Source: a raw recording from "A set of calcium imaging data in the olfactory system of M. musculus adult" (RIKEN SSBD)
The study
Two-photon GCaMP imaging in living adult mice at several stages of the olfactory system (sensory neuron cell bodies, their axon terminals in glomeruli, mitral/tufted cell dendrites and cell bodies), comparing activity during nasal airflow and during odors at several dilutions.

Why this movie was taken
It is one recording of many, here with an increase in nasal airflow (rates unknown); a companion trial used benzaldehyde 1:2000. It was not chosen for what it shows and may be uneventful. The site is olfactory bulb glomeruli, with signal inferred to be from mitral/tufted cell dendrites; GCaMP variant not recorded. Artificial sniffing is inferred, one cycle per 0.6 s. Stimulus times are not recorded; onset near 43 s is only inferred from other trials in the series, and the end is unknown. Both panels show the same 497 x 24 µm strip (0.66 µm per pixel). Top: gray fluorescence. Bottom: dF/F against the 36-41 s mean; black no change, red to yellow to white increases, blue to cyan decreases. 265 frames, 0.106 s apart, each the mean of 3 scans, cover 36.0-63.9 s of 70 s. The map is blurred (4 µm); there is no motion or bleaching correction, so shifts or fading can mimic signal.

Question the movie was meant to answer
Does glomerular calcium signal change when nasal airflow is increased, and if so where, when and in which direction?

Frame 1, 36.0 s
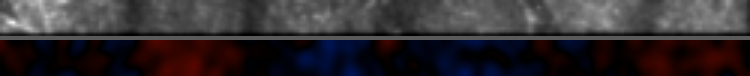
Olfactory glomeruli are neuropil balls where axons of sensory neurons sharing one odorant receptor excite the apical tufts of mitral and tufted cells, while periglomerular and short-axon cells shape the exchange by inhibition. GCaMP, probably in the mitral/tufted dendrites, reports calcium entering through glutamate receptors and voltage-gated channels. In other work, many sensory neurons also respond to the mechanical force of air, so faster flow could excite some glomeruli without added odor and, through lateral inhibition, suppress others. This trial asks which of these happens when airflow increases.

The strip cuts through about six glomeruli, seen as mottled patches roughly 60–80 µm wide, separated by dim gaps where juxtaglomerular cell bodies and vessels probably lie. The glomerulus at one end contains bright fine processes, likely dendrite branches; brightness here reflects indicator amount and resting calcium together, so it does not by itself mean activity.

The system is in its baseline period, with stimulus onset inferred to be seconds away. Calcium is not uniform: the second glomerulus from that bright end and the farthest one sit slightly above their own mean, while the two middle ones sit slightly below. These weak, glomerulus-sized offsets may be spontaneous or sniff-locked activity at different phases, but one frame cannot separate that from noise or drift.

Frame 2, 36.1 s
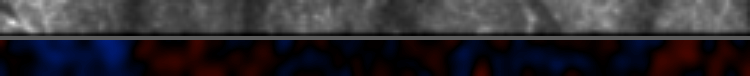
The glomeruli are still at rest, and no response can be identified in this 0.1 s step, about one sixth of the inferred sniff cycle. The end glomerulus with the bright processes slips from near its mean to weakly below it, most clearly on the side facing its neighbour. Its texture stays in place, so a sideways brain shift is an unlikely cause, though a change in focus is not excluded. The dip covers a whole patch of neuropil rather than scattered points, so calcium left by an earlier input could be clearing from the tufts, for instance between inhalations. One step is too short to separate that from noise or inhibition.

The second glomerulus and part of the farthest stay weakly above their means, though more patchily, so a slow component such as sniff-locked or spontaneous calcium remains possible there. The lows in the two middle glomeruli have largely broken up, which weakens the earlier idea that they mark a distinct sniff phase. Swings this size set the flicker that any airflow response must exceed.

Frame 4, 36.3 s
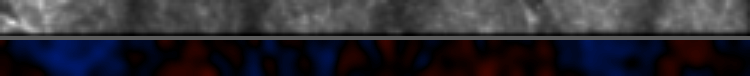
The glomeruli remain at baseline, but some of their weak fluctuations now look organised by glomerulus. The end glomerulus with the bright processes stays below its mean for about 0.2 s, and its low fills most of the neuropil, stopping near the gap before its neighbour. A low that lasts and respects the glomerular border is hard to explain by random noise, and the tissue texture does not move with it. The glomerulus next to the farthest one slides from mixed to broadly below its mean over two steps, while the farthest stays patchily above.

Tufts in one glomerulus share sensory input, so their calcium could fall together between inhalations, and different receptor inputs could put glomeruli at different phases. This is a guess: 0.2 s is only a third of the inferred sniff cycle, so the lows would have to recur about every 0.6 s. The fourth glomerulus rises weakly, then becomes patchy again, which is within the flicker.

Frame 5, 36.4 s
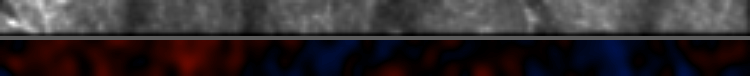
The glomeruli are still at baseline, but the end glomerulus with the bright processes swings from below its mean to weakly and patchily above it within one 0.1 s step. Sensory input arriving with an inhalation could do this, because calcium can enter the shared tufts quickly and GCaMP generally rises faster than it decays. The fine processes look brighter at the same moment, but they do not move sideways, and the neuropil away from them rises as much, so tissue movement is the weaker explanation.

The second glomerulus also rises, more strongly at its centre, while the third turns partly below its mean and the fifth keeps a smaller low. Neighbours moving in opposite directions argue against a change in laser power across the whole strip, but not against local noise. If sniffing drives the end glomerulus, its low should return near 36.8 s; this reversal alone cannot show a rhythm.

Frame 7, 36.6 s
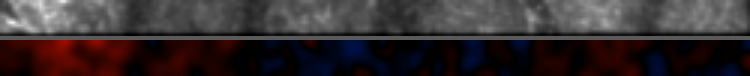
The end glomerulus with the bright processes, still at baseline, climbs further and holds its rise, as if calcium were building up in its shared tufts after the low at 36.1–36.3 s. The rise spreads evenly across most of the neuropil and is weakest in the brightest fine processes at its edge. That is the pattern of calcium rising in a whole glomerulus, not of those processes moving into focus. The second glomerulus rises with it at 36.5 s but falls back toward its mean by 36.6 s, while the fifth turns from below to weakly above. The third stays slightly below, within its flicker.

A low followed by a rise lasting several frames is what inhalation-driven input, filtered by GCaMP decay, would probably produce, with each glomerulus having its own timing. Lateral inhibition could hold the third down, but that is a guess. The end glomerulus should fall again within the next few frames if the 0.6 s cycle drives it.

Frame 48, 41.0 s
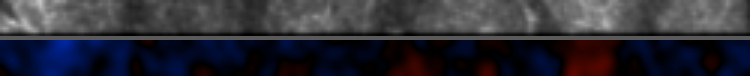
The glomeruli remain in the baseline period, yet several are already beating with the artificial sniff. From 36.6 to 41.0 s calcium in the end glomerulus rises and falls about eight times, 0.60 s apart. The second keeps the same rhythm slightly earlier and the fifth slightly later, each with a steady lag. Sensory neurons sensitive to moving air probably drive the tufts with every inhalation even without added odor; in rats, some mitral/tufted cells take up a respiratory pattern when deodorized air flows (PMC3027679). Movement is a poor explanation, because the tissue shifts by only hundredths of a micrometre and the swing has one sign across the whole end glomerulus.

The fifth gives its largest beat at 40.8 s, about twice its usual size, while its neighbours stay near or below their means. It falls on the regular beat, so it looks like one strong inhalation-linked input rather than a separate spontaneous event. The third and fourth beat much more weakly, and the farthest shows no clear 0.6 s rhythm.

The end glomerulus's average level also sinks slowly, while the fifth's does not, so uniform bleaching is unlikely. An airflow response must exceed this rhythm.

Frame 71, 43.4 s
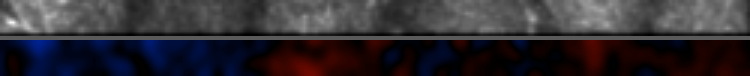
The glomeruli have reached the inferred airflow onset near 43 s without a clear, shared calcium response. The farthest glomerulus has the most coherent rise: it lifts from about 42.3 s, is strongest at 43.0–43.1 s, then fades to weak and patchy by 43.3–43.4 s. Its early start and fading over about 1 s, longer than one sniff, resemble a slow spontaneous fluctuation in its tufts more than a sustained drive, though the true onset time is unknown.

The end glomerulus with the bright processes is low at 42.8–43.0 s, slightly raised at 43.2 s and low again at 43.4 s, staying on the 0.6 s beat it has kept since the start. The second shares that beat, which explains why the brief rise seems to cross the gap between them. The tissue does not shift enough to produce it, so inhalation-linked calcium in both sets of tufts is the better reading.

The third glomerulus turns broadly but weakly positive at 43.4 s. Faster airflow could be starting to excite its tufts, but one frame cannot show that; the rise must persist or grow.

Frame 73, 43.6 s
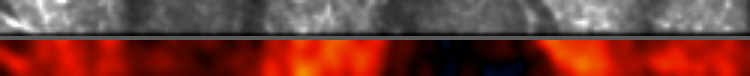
The tufts of most glomeruli now load with calcium together, the first strong, shared response and probably the answer to faster airflow, just after the inferred onset. The third glomerulus leads: its weak rise at 43.4 s grows over the next two frames, so it was probably the start of this response. The farthest is clearly up by 43.5 s, while the fifth is only weakly up then and jumps by 43.6 s. The end glomerulus swings from below its mean to well above it; the second rises only weakly.

The fourth stays near its mean, and the signal stops sharply at the borders of the third and fifth. A change in laser power or movement of the whole tissue should not spare one glomerulus so cleanly. Inputs probably differ in their sensitivity to air force, giving different strengths and delays; the fourth may lack such drive or have it cancelled by inhibition. Only persistence beyond one 0.6 s cycle would separate sustained drive from one strong inhalation.

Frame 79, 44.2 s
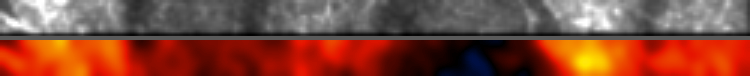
The responding tufts stay loaded with calcium for about one inferred sniff cycle, but each glomerulus has its own time course. The third, which led, is highest at 43.6–43.7 s and loses more than half of its rise by 44.0 s. The end glomerulus and the fifth peak later, around 43.8–43.9 s, then ease only partly. The farthest jumps with the others, pauses, and starts climbing again from 44.0 s, while the second gains only a weak rise. Different sensory inputs, or different feedback inhibition of axon terminals and tufts, could produce these early-transient and later-sustained patterns.

The third climbs again at 44.1–44.2 s, roughly 0.6 s after its first rise, and the end and fifth also turn up at 44.2 s. The end glomerulus's first peak falls where its baseline beat was due, so the response rides on the sniff rhythm already present. A second inhalation adding calcium before the first load clears is better evidence for continuing drive than persistence alone.

The fourth remains unexcited. A small central low appears from 43.9 s, but it is within that glomerulus's baseline flicker and cannot be read as inhibition.

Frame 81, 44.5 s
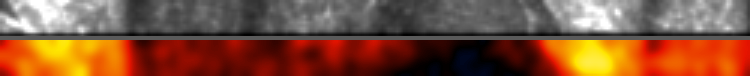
The second wave of calcium now reaches the late-responding tufts while the early responder is already falling. The end glomerulus and the fifth climb step by step from 44.2 to 44.5 s, whereas the third, raised at 44.1–44.2 s, fades across its neuropil. The same order, third first and these two later, occurred about 0.6 s before. That repeat strengthens the case for renewed drive with each inhalation, and for differences in timing that belong to the glomeruli themselves: the third peaks about 0.2 s before the end and fifth.

In the end and fifth glomeruli, new calcium probably arrives before the previous load is cleared, so the signal adds up, and the end one passes its first peak. The third may get briefer or adapting sensory input, or stronger feedback inhibition; the movie cannot tell these apart. The farthest keeps climbing without a clear dip between the two waves, so its tufts may integrate a slower or more continuous input. The second stays weak.

The fourth still stays near its mean. Its faint central low is no larger than its swings before the response, so there is no measurable suppression.

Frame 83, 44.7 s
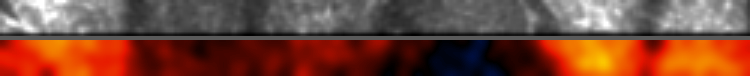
Calcium now ebbs from the strongly driven tufts, probably because clearance outpaces entry in the trough between two inhalations. The end glomerulus and the fifth both fall stepwise from 44.5 to 44.7 s but stay well above baseline, as expected if the next input arrives before they recover. The second also fades. The third stops falling at 44.6 s and edges up by 44.7 s while the end and fifth are still dropping, as expected if each inhalation reaches it first, though this step is small.

The farthest glomerulus does the opposite of the end and fifth, reaching the top of a climb that began near 44.0 s and added about half again to its first rise. Its tufts probably sum input over more than one inhalation, or receive it by a slower route; the contrast also argues against a uniform brightness change.

The fourth's faint low looks wider in this frame, but the glomerulus as a whole stays at its mean. Nothing here exceeds its baseline flicker, so suppression is not shown.

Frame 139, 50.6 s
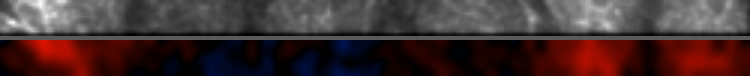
The system has moved from a strong, widespread response to a weaker, selective one. Most of the fall came early: the third was back near its mean by about 47 s, while the end and fifth sank over roughly 3 s to about a third of their peaks and then held a pulsing plateau. The farthest kept much more of its calcium and surged again near 47.3 s. Sensory adaptation or growing feedback inhibition fits better than an end to the airflow increase, because the decline is gradual and three glomeruli stay raised; in the companion odor trial, two strongly driven glomeruli lose their signal within about 0.5 s once drive stops.

The end and fifth still pulse every 0.60 s, the beat they had before the stimulus, with their latest peaks at 50.4–50.5 s. The farthest falls as they peak, but its swings are slower and irregular, about once a second, so this opposition is not a fixed phase. Its tufts are probably driven or held active by something other than single inhalations.

The fourth's lows near 50 s, and similar ones in the third, stay within baseline flicker, so neither suppression nor progressive bleaching is needed to explain them.

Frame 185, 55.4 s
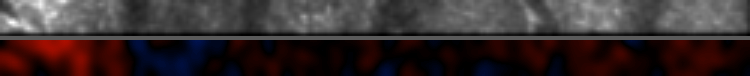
The lasting calcium load keeps draining from the tufts, but drive has not stopped. The farthest surged again at 51.0 s and then declined in irregular waves, while the fifth's pulses shrank; both still average above baseline near 55 s. The end glomerulus now returns to about its baseline mean between beats, as at 54.8–55.0 s, whereas at 44.7 s its trough stayed well above it. It then fills almost to its border at 55.1 s, peaks at 55.2–55.3 s and falls by 55.4 s. That fall matches the GCaMP decay in the companion trial, a time constant of about 0.3–0.5 s, so movement is not needed.

The end and fifth keep their 0.60 s beat. The farthest happens to be high at 54.8 s and fades as the end one rises, but it does not follow that beat, so this order is not a phase relation.

The third and fourth hover near their means, which argues against progressive bleaching. The second is low at 54.8–54.9 s and again at 55.4 s, probably the troughs of its own beat.

Adapted sensory input or feedback inhibition of a continuing airflow drive is the likeliest cause of the slow decline.

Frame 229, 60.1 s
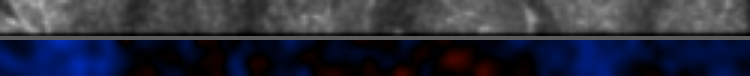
The glomeruli now lose their drive, in a fairly abrupt sequence that probably marks the end of the extra airflow. The end glomerulus falls through its baseline by about 55.9 s. The fifth gives a last pulse at 55.9 s and is also below baseline by 56.5 s. The farthest instead surges twice, at 56.0 and 56.5 s, before its calcium collapses to the pre-stimulus mean by about 57.3 s. Release from inhibition as its neighbours fell silent could allow that late surge, but this is a guess.

The end and fifth overshoot their baselines and stay about 10% low on the map through 60.1 s. The end one still beats every 0.6 s, and the fifth more faintly, at roughly half to two thirds of their pre-stimulus size, so their tufts probably receive weaker rhythmic input. Adapted sensory neurons, lasting presynaptic inhibition, or airflow below its earlier level could cause this. The third and fourth do not change, and the drop takes under a second, which argues against bleaching; a focal change confined to these two is unlikely but not excluded.

The second sags slightly. The fourth's weak rise at 59.7–59.9 s is no larger than some before the stimulus, so it does not show release from inhibition.

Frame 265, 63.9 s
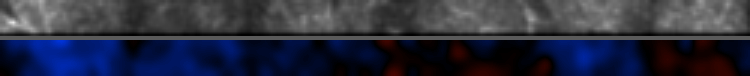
The system ends with its extra calcium gone and the end and fifth glomeruli still below their pre-stimulus means, with no sign of recovery since about 57 s. The end one keeps its 0.6 s pulsing on this reduced level: it is lowest at 63.3 s, recovers partly by 63.6–63.7 s and sinks again. Its tufts probably still receive inhalation-linked input, weaker than before the stimulus. The farthest rises briefly above its mean at 63.6–63.8 s, like its irregular fluctuations at baseline; it does not share the end one's beat.

The weakly driven second glomerulus has sunk gradually, and it does the same late in the companion odor trial, so slow drift or bleaching may explain its loss. The end glomerulus shows no comparable fall below baseline in that companion trial, and here it dropped abruptly, so a real loss of drive remains the better reading for the end and fifth.

Overall, increased airflow probably excited five of six glomeruli from about 43.4 s: briefly in the third, with strong adaptation in the end and fifth, and for about 13 s in the farthest. Suppression of the fourth is not shown, and without recorded stimulus times the offset near 56 s is inferred.

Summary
In each glomerulus, sensory axons sharing one receptor excite mitral/tufted tufts. GCaMP, probably in those tufts, reports calcium entry, filtered by its decay and shaped by local inhibition. From 36 to 43 s the end, second and fifth glomeruli already beat weakly every 0.60 s with the inferred artificial sniff; the farthest did not follow that beat. From 43.4 s the third led a shared rise, and by 43.6 s it, the end, fifth and farthest were strongly up, the second weakly, while the fourth stayed near its mean. A second wave about 0.6 s later kept the order, the third peaking about 0.2 s before the end and fifth.

The glomeruli then diverged. The third returned near baseline by about 47 s. The end and fifth sank over about 3 s to a third of their peaks and pulsed on until about 55.5 s. The farthest stayed raised for about 13 s, with slow irregular waves and a last surge at 56.0–56.5 s. The end and fifth fell below baseline between 55.9 and 56.5 s and stayed low to 63.9 s, with weaker pulses; the farthest dropped to baseline by about 57.3 s.

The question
Largely answered for direction, place and timing. Glomerular calcium increases from about 43.4–43.6 s in five of six glomeruli: strongly in the third, end, fifth and farthest, weakly in the second. The 43.6 s frame shows it best. The response stands well above the baseline sniff rhythm, spares one glomerulus, and comes without measurable sideways tissue movement. The companion odor trial of the same strip also rises from 43.4 s and begins to fall near 55.1 s, so a stimulus of about 12 s is likely, and the drops near 56 s here probably mark airflow returning. Decreases after that, in the end and fifth, are abrupt and lasting. The fourth's small lows are within baseline flicker. Without stimulus times, a no-change control or repeats, the rise still cannot be firmly assigned to airflow.

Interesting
1. The third glomerulus leads and fades by about 47 s, while the farthest stays raised for about 13 s and ignores the 0.6 s beat. Receptor-specific adaptation, feedback inhibition or slower integration could separate them. The difference is secure; its cause is not. Repeat airflow steps while imaging axon terminals and tufts, with and without GABA-B blockade.

2. The fourth stays unexcited between responding neighbours at 43.6 s, yet responds strongly in the benzaldehyde trial, so its indicator and input work. Its inputs may be insensitive to air force, or inhibition may cancel them. Active suppression is not shown. Image its sensory terminals at several flow rates, and test local GABA blockade.

3. The end and fifth, driven for seconds, drop below baseline near 56 s, and their sniff-locked pulses shrink to roughly half to two thirds of their earlier size. This looks like a post-stimulus undershoot from adapted sensory neurons or lasting inhibition. Confidence is moderate: the step is abrupt, the third and fourth do not share it, and the end glomerulus shows no such fall in the companion trial, but this is one trial and focus was not monitored. Use repeats with a calcium-insensitive reference, recorded airflow, and steps of different lengths.

